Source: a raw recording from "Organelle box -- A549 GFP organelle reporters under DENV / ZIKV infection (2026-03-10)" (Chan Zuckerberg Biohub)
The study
Live A549 human lung adenocarcinoma cells, each well carrying one GFP-tagged organelle marker (NPM1, H2BC21, ACTB, SLC3A2 or G3BP1), were imaged in 3D every 6 h on a spinning-disk confocal, in two uninfected wells, one Dengue virus well and one Zika virus well.

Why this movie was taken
It is one of 15 ACTB fields from Zika well D3, part of a systematic collection comparing organelle markers with and without virus; it was not chosen for any event. Left panel: GFP-tagged ACTB (actin cytoskeleton marker), maximum projection that may not span the whole cell depth, gamma 0.7, brightest parts may saturate. Right panel: label-free phase of the same field, one plane, reconstructed from brightfield. 0.353 µm per pixel. Only 4 frames, at 0, 6, 12 and 18 h after the first; filming began a few hours after virus was added, exact time and dose not given. No channel reports which cells are infected. Cells can move, divide or detach unseen between frames. No correction for bleaching, drift or focus. Fields of one well may overlap and are not independent replicates.

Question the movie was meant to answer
Do the shape, number and GFP-actin signal of cells in a Zika-exposed well change over 18 h, and does any change differ from uninfected wells?

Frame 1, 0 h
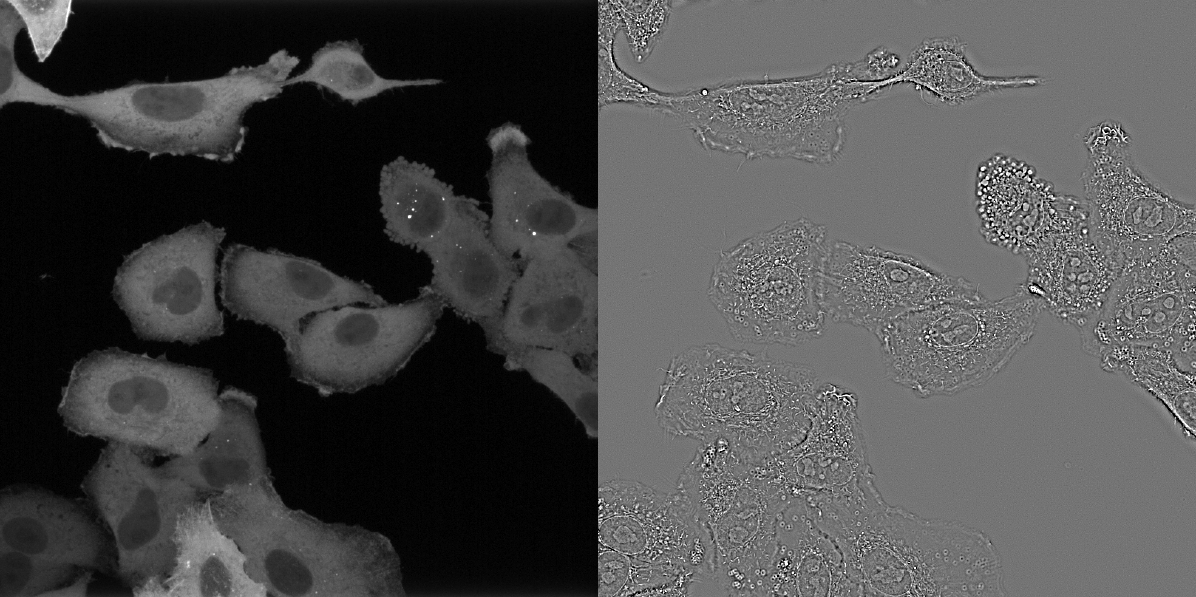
These A549 lung epithelial cells are mostly attached and spread, in loose groups with open substrate between them, a few hours into Zika exposure. Actin cycles between soluble monomers and filaments that brace the cortex, push out the leading edge and, with myosin, pull the cell forward. GFP-ACTB reports both pools: the even cytoplasmic glow is probably largely monomer, while brighter ruffles and small spikes along free margins mark filament-rich edges. Nuclei are dim, as expected because cells export actin from them. Brightness differs between neighbours, probably reflecting reporter level and cell thickness more than infection.

Two cells at the top are drawn into long, thin processes, consistent with migration or incomplete retraction. One cell at the edge of the right-hand cluster stands out: rounded blebs ring its margin, its phase texture is coarse, and it holds bright ACTB puncta. Its cortex is probably detaching from the membrane under stress or early death, but virus cannot be assigned as the cause.

In other work, Zika replicates on remodelled ER and can rearrange the cytoskeleton and kill cells over a day or more. The test is whether shape, number and actin change here beyond what uninfected wells show; this frame is only the baseline.

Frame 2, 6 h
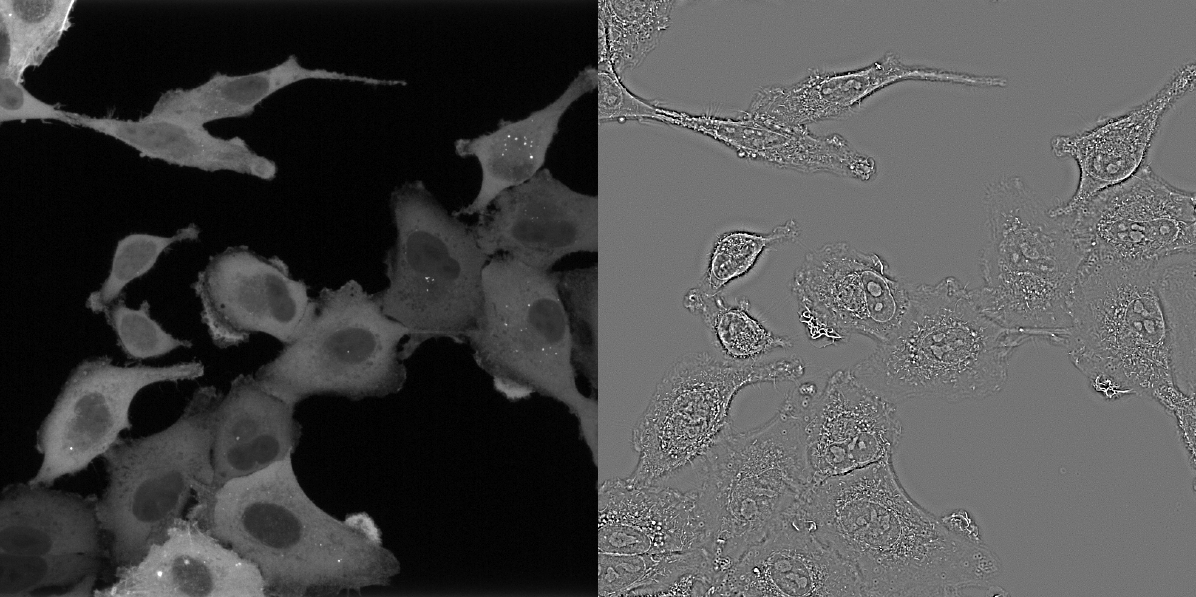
The cells are still motile and at least one has probably divided, so nothing yet resembles collapse of the layer. Where one large, spread cell sat at the left, two small, tapered cells now lie end to end, likely its daughters still respreading, though division happened unseen. Their nuclei hold about three quarters of the ACTB signal of the cytoplasm, against about half in their neighbours; thicker cytoplasm over the nucleus could do this, and in other work actin also enters nuclei early in G1.

Elsewhere the cells have remodelled their edges: the broad upper cell has narrowed to a spindle, and a central cell carries thick, ACTB-rich ruffles, signs of active actin assembly.

That ruffled cell now has an ACTB-poor patch about as large as the nucleus it lies against, and a cell below it has a smaller one. Crowded organelles, perhaps remodelled ER, could exclude actin there, but infection is unproven.

No ring of blebs remains. Spread cells with similar bright puncta now occupy the blebbing cell's place, so it may have recovered, though it could have moved or detached; early death is not supported.

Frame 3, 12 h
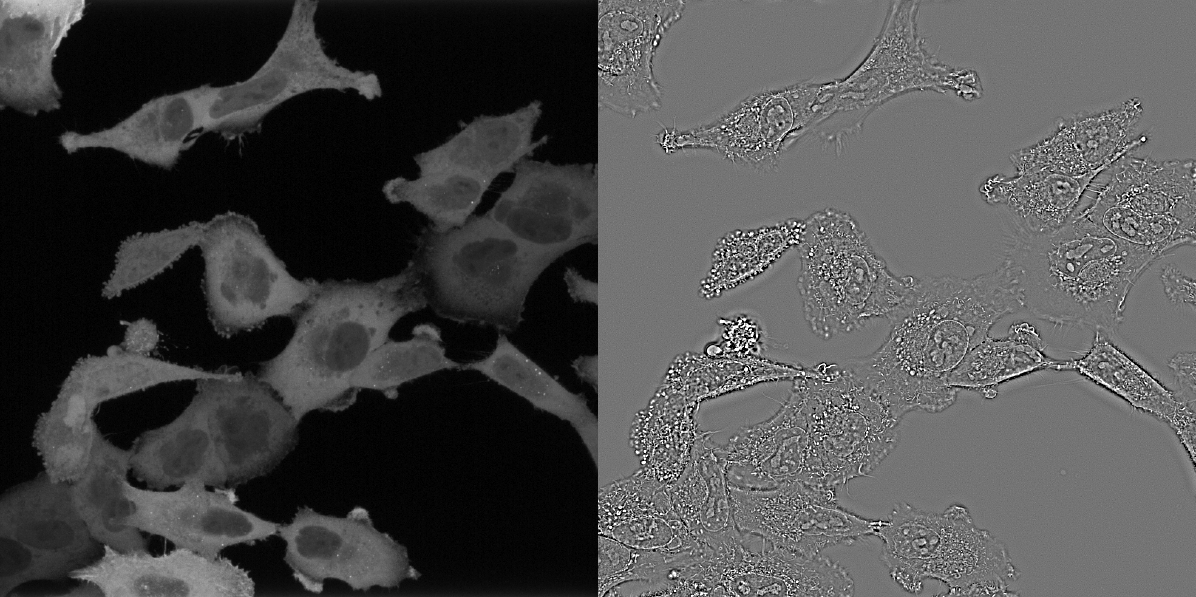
The layer is still motile and dividing unseen, while many more cells now carry a remodelled region beside the nucleus. The cell that was ruffled at 6 h has an indented nucleus wrapped around a large ACTB-poor patch with small satellite compartments. The larger spread cell beside it has a clearer patch and round, actin-excluding holes, probably vacuoles or swollen organelles; a dim cell to its right has a lobed nucleus over a patch holding ACTB puncta. In other work, Zika RNA gathers in perinuclear factories from about 12 h (PMC5915449) and infected cells concentrate their ER beside the nucleus from about 16 h (PMC10754076). This fits, but lobed nuclei were already present at 0 h, and stress or organelle crowding could also explain it.

Two pairs of small cells now lie where single large cells had spread at 6 h, one at the right and one below, each pair joined by a thin strand, probably a late intercellular bridge. The lower two match each other in area and together equal the earlier cell, so both are probably recent sisters.

At the left, only one tapered cell of the earlier pair is evident, now coarse in phase and fringed with blebs. The curved cell below it is also blebbed and has lost most of its nuclear contrast. Between them a small, rough body is probably a dying cell, perhaps the other tapered one, though six hours is too long to trace it. Most cells remain attached, so damage looks local.

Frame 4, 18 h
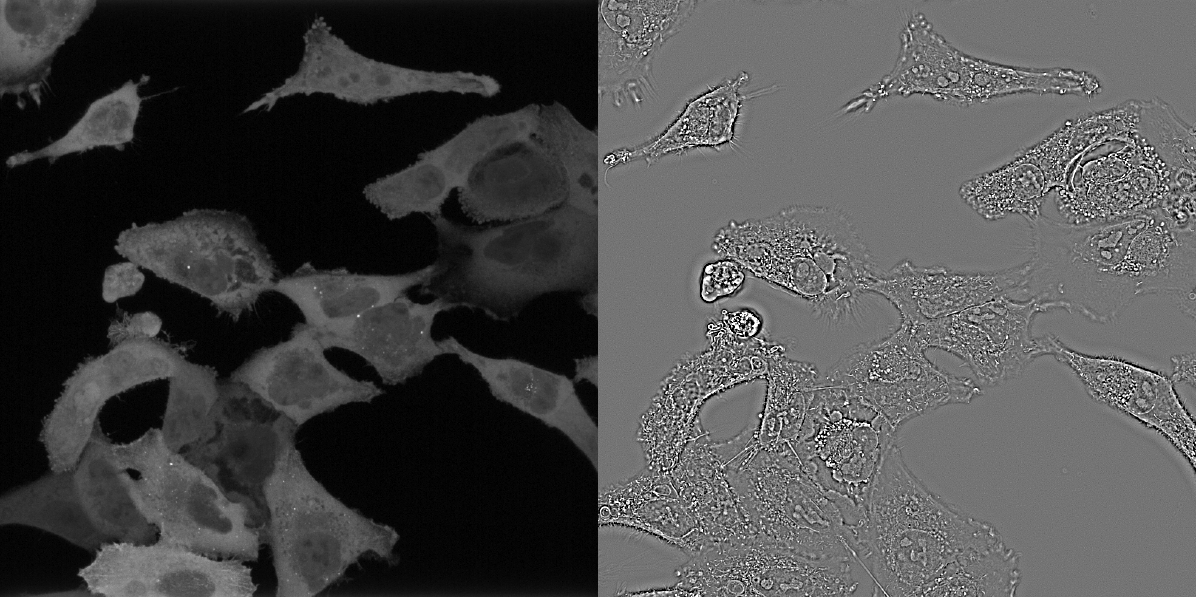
Most cells are still attached and moving, but local death and internal remodelling have both advanced. Two compact bodies, rough in phase, now sit where the blebbed body and one end of the coarse tapered cell were. The lower one lies among ACTB-bearing strands, probably retraction fibres or membrane remnants. The tapered cell may have rounded up and died, but its neighbour now extends over the same ground and keeps a coarse, blebbed end there, so overlap or joining is as likely. The curved, blebbed cell below is still attached with a smoother margin, so blebbing has not doomed it.

Two cells have changed most. In that neighbour, irregular, actin-excluding compartments crowd the nucleus, and fine spikes fringe its margin. A dim cell in the lower cluster shows the same in stronger form, with ACTB-poor lobes around a nuclear region sharply outlined in phase. Several round, ACTB-poor holes also mark the upper triangular cell. Swollen vacuoles probably displace the actin-containing cytoplasm, which fits the ER-derived vacuolation described for Zika (PMC6971992) but also general stress.

The upper pair has separated, one cell trailing a thin fibre, so contractility and migration persist. The cells still cover about 43% of the field, as at 0 h, and typical GFP-ACTB signal is only slightly lower, which thinning or bleaching could explain. Shape and actin distribution have changed over 18 h without collapse of the layer, but also without net spread into open substrate.

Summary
These A549 cells move and hold their shape by cycling actin between monomers and filaments. GFP-ACTB reports both pools, as cytoplasmic glow and as brighter margins. At 0 h most cells were spread and nuclei largely excluded ACTB, while one cell was ringed by blebs. By 6 h edges had been rebuilt, with thick ruffles and tapered processes; two small cells lay where one large cell had been, probably after an unseen division, and a nucleus-sized ACTB-poor patch lay beside the ruffled cell's nucleus. By 12 h many cells showed such patches, some with round holes in the cytoplasm; two bridged pairs of small cells pointed to further divisions, and two cells at the left were blebbed beside a small rough body. By 18 h two compact bodies occupied that area, and irregular actin-excluding compartments crowded the nuclei of two cells. Most cells stayed attached and kept remodelling their edges, so motility and some division continued beside local damage.

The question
Partly. Shape: cells changed between every pair of frames, but spread, triangular and spindle forms persisted. Number: by eye there were about twenty cells throughout, and cell cover stayed at 42–43%, whereas in four uninfected fields it rose from 37–47% to 59–67%. Three of those fields caught rounded mitotic cells; this one caught none, only probable daughters. Weak growth may therefore reflect fewer divisions, some loss or movement across the field edge; a second Zika field rose from 44% to 60%, so it is not uniform across the well. Signal: typical GFP-ACTB brightness fell about 7%, within the 3–16% fall of the uninfected fields, so dimming is not a Zika effect here. ACTB distribution changed more informatively. Irregular compartments crowding the nucleus, sharply outlined in phase, appeared here and in several cells of the second Zika field at 18 h; the uninfected fields viewed showed no comparable phase-outlined compartments, although one cell had an irregular ACTB-poor patch. They fit the ER-derived vacuolation described for Zika (PMC6971992). Lobed nuclei, blebbed cells and bright puncta occur in uninfected wells too and are not specific. Two Zika fields from one well and no infection marker cannot prove cause; in other work wild-type A549 layers kept their cover for six days after low-dose Zika (PMC7349056), so limited death by 18 h is unsurprising.

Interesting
First, the coarse tapered cell at 12 h showed almost no nuclear exclusion of ACTB, and the 6 h pair showed weak contrast. Thick cytoplasm, early G1 or failing nuclear transport before death could do this. Confidence is low; optical sections with nuclear-envelope and caspase reporters every few minutes would test it.

Second, at 18 h a large rounded body, edged by a phase crescent and fringed with fine blebs along its free margin, encloses a nucleus in the upper right cluster. The blebbed margin suggests a cell overlapped by, or pressed into, its neighbour more than a simple vacuole. The structure is clear but its identity is not; membrane labelling in full 3D would decide.

Third, bright ACTB puncta were present in a few cells from 0 h and in some cells later. They could be actin-coated vesicles, aggregates or lysosomal GFP. Uninfected cells carry them too, so they are probably not viral; phalloidin and LAMP1 staining would separate the options.

